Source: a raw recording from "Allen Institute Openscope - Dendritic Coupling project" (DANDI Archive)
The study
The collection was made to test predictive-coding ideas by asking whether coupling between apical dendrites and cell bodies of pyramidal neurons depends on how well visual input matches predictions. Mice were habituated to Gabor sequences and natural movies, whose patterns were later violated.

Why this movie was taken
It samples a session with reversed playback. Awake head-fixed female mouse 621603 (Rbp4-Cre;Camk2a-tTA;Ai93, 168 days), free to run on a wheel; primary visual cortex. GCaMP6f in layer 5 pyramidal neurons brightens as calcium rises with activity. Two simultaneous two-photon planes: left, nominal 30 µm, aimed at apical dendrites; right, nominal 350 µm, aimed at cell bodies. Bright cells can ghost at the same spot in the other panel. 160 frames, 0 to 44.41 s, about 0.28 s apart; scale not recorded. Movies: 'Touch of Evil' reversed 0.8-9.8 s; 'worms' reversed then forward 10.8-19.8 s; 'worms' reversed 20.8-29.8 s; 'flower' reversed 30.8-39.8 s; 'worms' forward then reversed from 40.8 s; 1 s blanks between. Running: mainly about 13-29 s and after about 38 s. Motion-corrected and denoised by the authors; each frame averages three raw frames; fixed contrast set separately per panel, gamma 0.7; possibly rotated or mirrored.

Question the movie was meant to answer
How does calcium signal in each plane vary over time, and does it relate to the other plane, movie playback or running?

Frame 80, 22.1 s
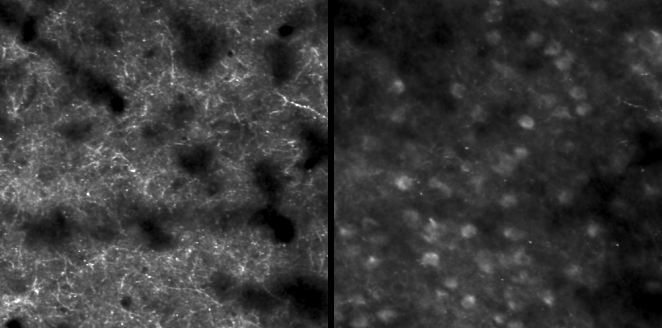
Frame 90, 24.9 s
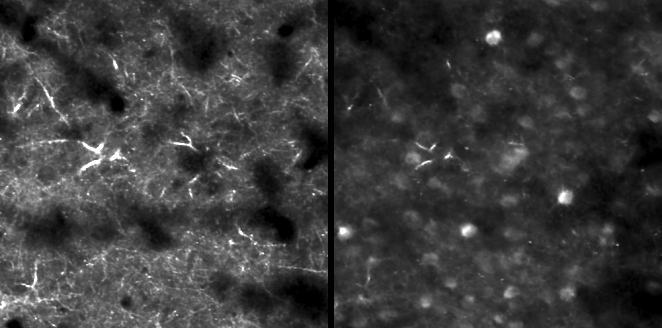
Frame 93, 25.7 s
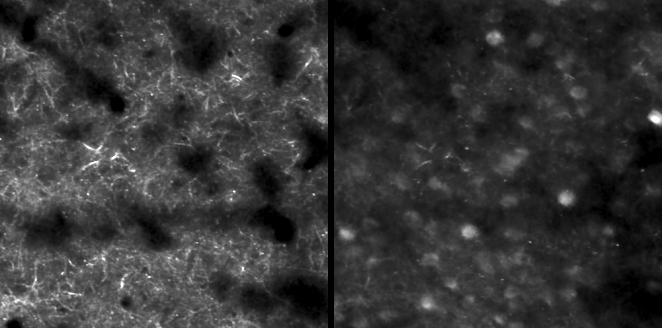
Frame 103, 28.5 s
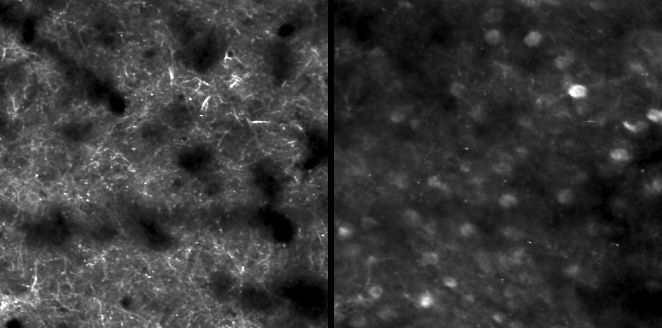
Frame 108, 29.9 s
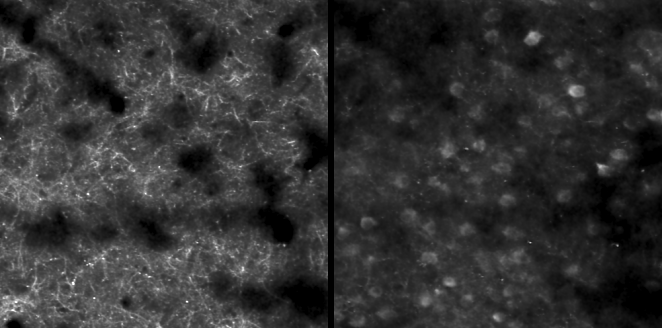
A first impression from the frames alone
One thick tuft segment appears to activate repeatedly, sometimes with weak somatic activity, across films and running states. Seen: a bright short segment at nearly the same place next to the small gap appears at 21.5, 25.7 (weaker), 35.5 and 40.5-40.8 s, with a second segment nearby in the first three. At 21.5 and 40.8 s somata in view rise only moderately. The notes treat these as unrelated events. They span reversed 'worms', reversed 'flower' and a blank, and occur both at rest and while the mouse runs. Inference: this may be one neuron's proximal tuft or an apical branch point with high dendritic excitability, driven locally or by a soma outside the field. The segment shifts slightly and looks more oblique at 35.5 s, so two neighbouring dendrites are possible.

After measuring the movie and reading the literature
Two neighbouring dendrites, not one, light up repeatedly
A bright stretch of nerve-cell branch that seemed to fire four times is best read as two neighbouring branch pieces: one lit three times, each time (3 of 3) together with the same two other pieces, and the other lit once with a different partner.

The first reader saw a short bright dendrite beside a small round gap light up at 21.5, 25.7, 35.5 and 40.5 s, and suggested one excitable segment acting across films and running states. There is no z-stack and only 44 s, so which cell is involved, and why it fires, cannot be tested here.

The flashes are real, but 3 of the 4 belong to one piece and 1 to another. The field is steady to 0.15 px. A curved piece, A, lights at 21.5, 25.5 and 40.6 s; a straight piece, B, about 11 px away, lights at 35.5 s. Each is at baseline in the other's events, and event images correlate at 0.84-0.90 within A but 0.00-0.05 between A and B. This meets the reader's own refutation test. A weaker flash at 13.1 s overlaps B but matches it poorly and stays unassigned.

Two other pieces, C1 and C2, roughly 50 px away, light with A in 3 of 3 events, including the one thought to lack a partner. Because they were picked from those events, I left each out in turn: both were found again every time, and no other of 126 frames matched their held-out rise. Among other active frames, two or more shared companions arise in 2% of triplets, so chance is small but not nil. The simplest reading, inferred and not traced, is one tuft cut by the plane.

Running is confounded. All 3 A events fall in running, but chance gives that about one time in eight, and background texture shifts with running, as axial movement would give (PMC7318612). A stays faintly visible at rest and shows no event there.

Somata were not unusually quiet: 13-20 of 162 candidates rose at each A event, against a median of 8; none rose afresh in all three. The parent soma may be out of view or already active.

Could processing have made this? Averaging three raw frames and denoising can blur timing and hide weak events, and the single plane cuts a tuft into pieces; neither would create two fixed, mutually exclusive shapes. The short excerpt limits counts to three and one. Crosstalk puts ghosts of dendrites in the soma panel.

Recurrent segments also occur in 2 of 4 other movies. Widespread tuft transients, rare branch-specific ones, and neighbours mistaken for local events are already published (PMC6974354). What remains is a correction about these events, useful for curation and biologically ordinary.

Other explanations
(1) One excitable segment firing alone: against it, C1 and C2, roughly 50 px away, rise in 3 of 3 A events; about 3%. (2) A and B are one dendrite seen at two depths as running shifts focus: the index differs, but the shapes lie side by side, each is dark in the other's event, and A stays faintly visible at rest; about 6%. A and B as different branches of one neuron: about 10%. (3) A, C1 and C2 from two or more synchronous neurons: not excluded; about 15-20%, since two or more companions arise in 2% of triplets of other active frames. (4) Apical events without somatic spikes: 0 of 162 candidates rise freshly in all three, but the soma may be out of view or already active; untestable, about 10%. (5) Locomotion-gated tuft: 3 of 3 in running, chance 0.125, confounded by focus. (6) Focus or crosstalk artefact making the flashes: the index changes slowly while transients last 2-3 frames, and the crosstalk seen runs tuft to soma panel (B2 ghost slope 0.26, r 0.83; A1 and A2 ghosts weak, r 0.36-0.37); about 2%.

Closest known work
Nearest: PMC6974354 (opened by passages): mouse V1 layer 5 tufts have widespread, highly correlated transients; branch-specific events are under 3% and unaffected by locomotion; contamination from other labelled dendrites is named as a source of false local events. Same: co-activation across pieces and the neighbour confusion. Differs: sparse labelling and reconstructed cells there, untraced pieces here. PMC7318612 (opened by passages): axial shifts during running make V1 boutons brighten or dim; same confound, different structure. PMC10192216 and PMC10860604 (opened by passages): discontinuous dendritic ROIs; the latter says somata and dendrites were not recorded in the same neurons. Left as new: nothing in kind, only the assignment of these events in this clip.

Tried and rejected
Sought a soma rising with each A event: 0 of 162 above about 2 sigma in all three; the best-correlated 'soma', y262 x69, lies at C1's position and is probably its ghost. A looser elevation test gave 6 against 3.4 expected, uninformative. Counting the 13.1 s event as a second B event: shape and partner do not match. Locking to the visual movies: A events fall 0.7 s and 4.6 s into reversed 'worms' and about 0.3 s before a movie, in the blank; too few to test. First companion null (0 of 2,000) was too easy and is replaced by leave-one-out and an active-frame null. A first multi-movie script returned no output and was replaced.

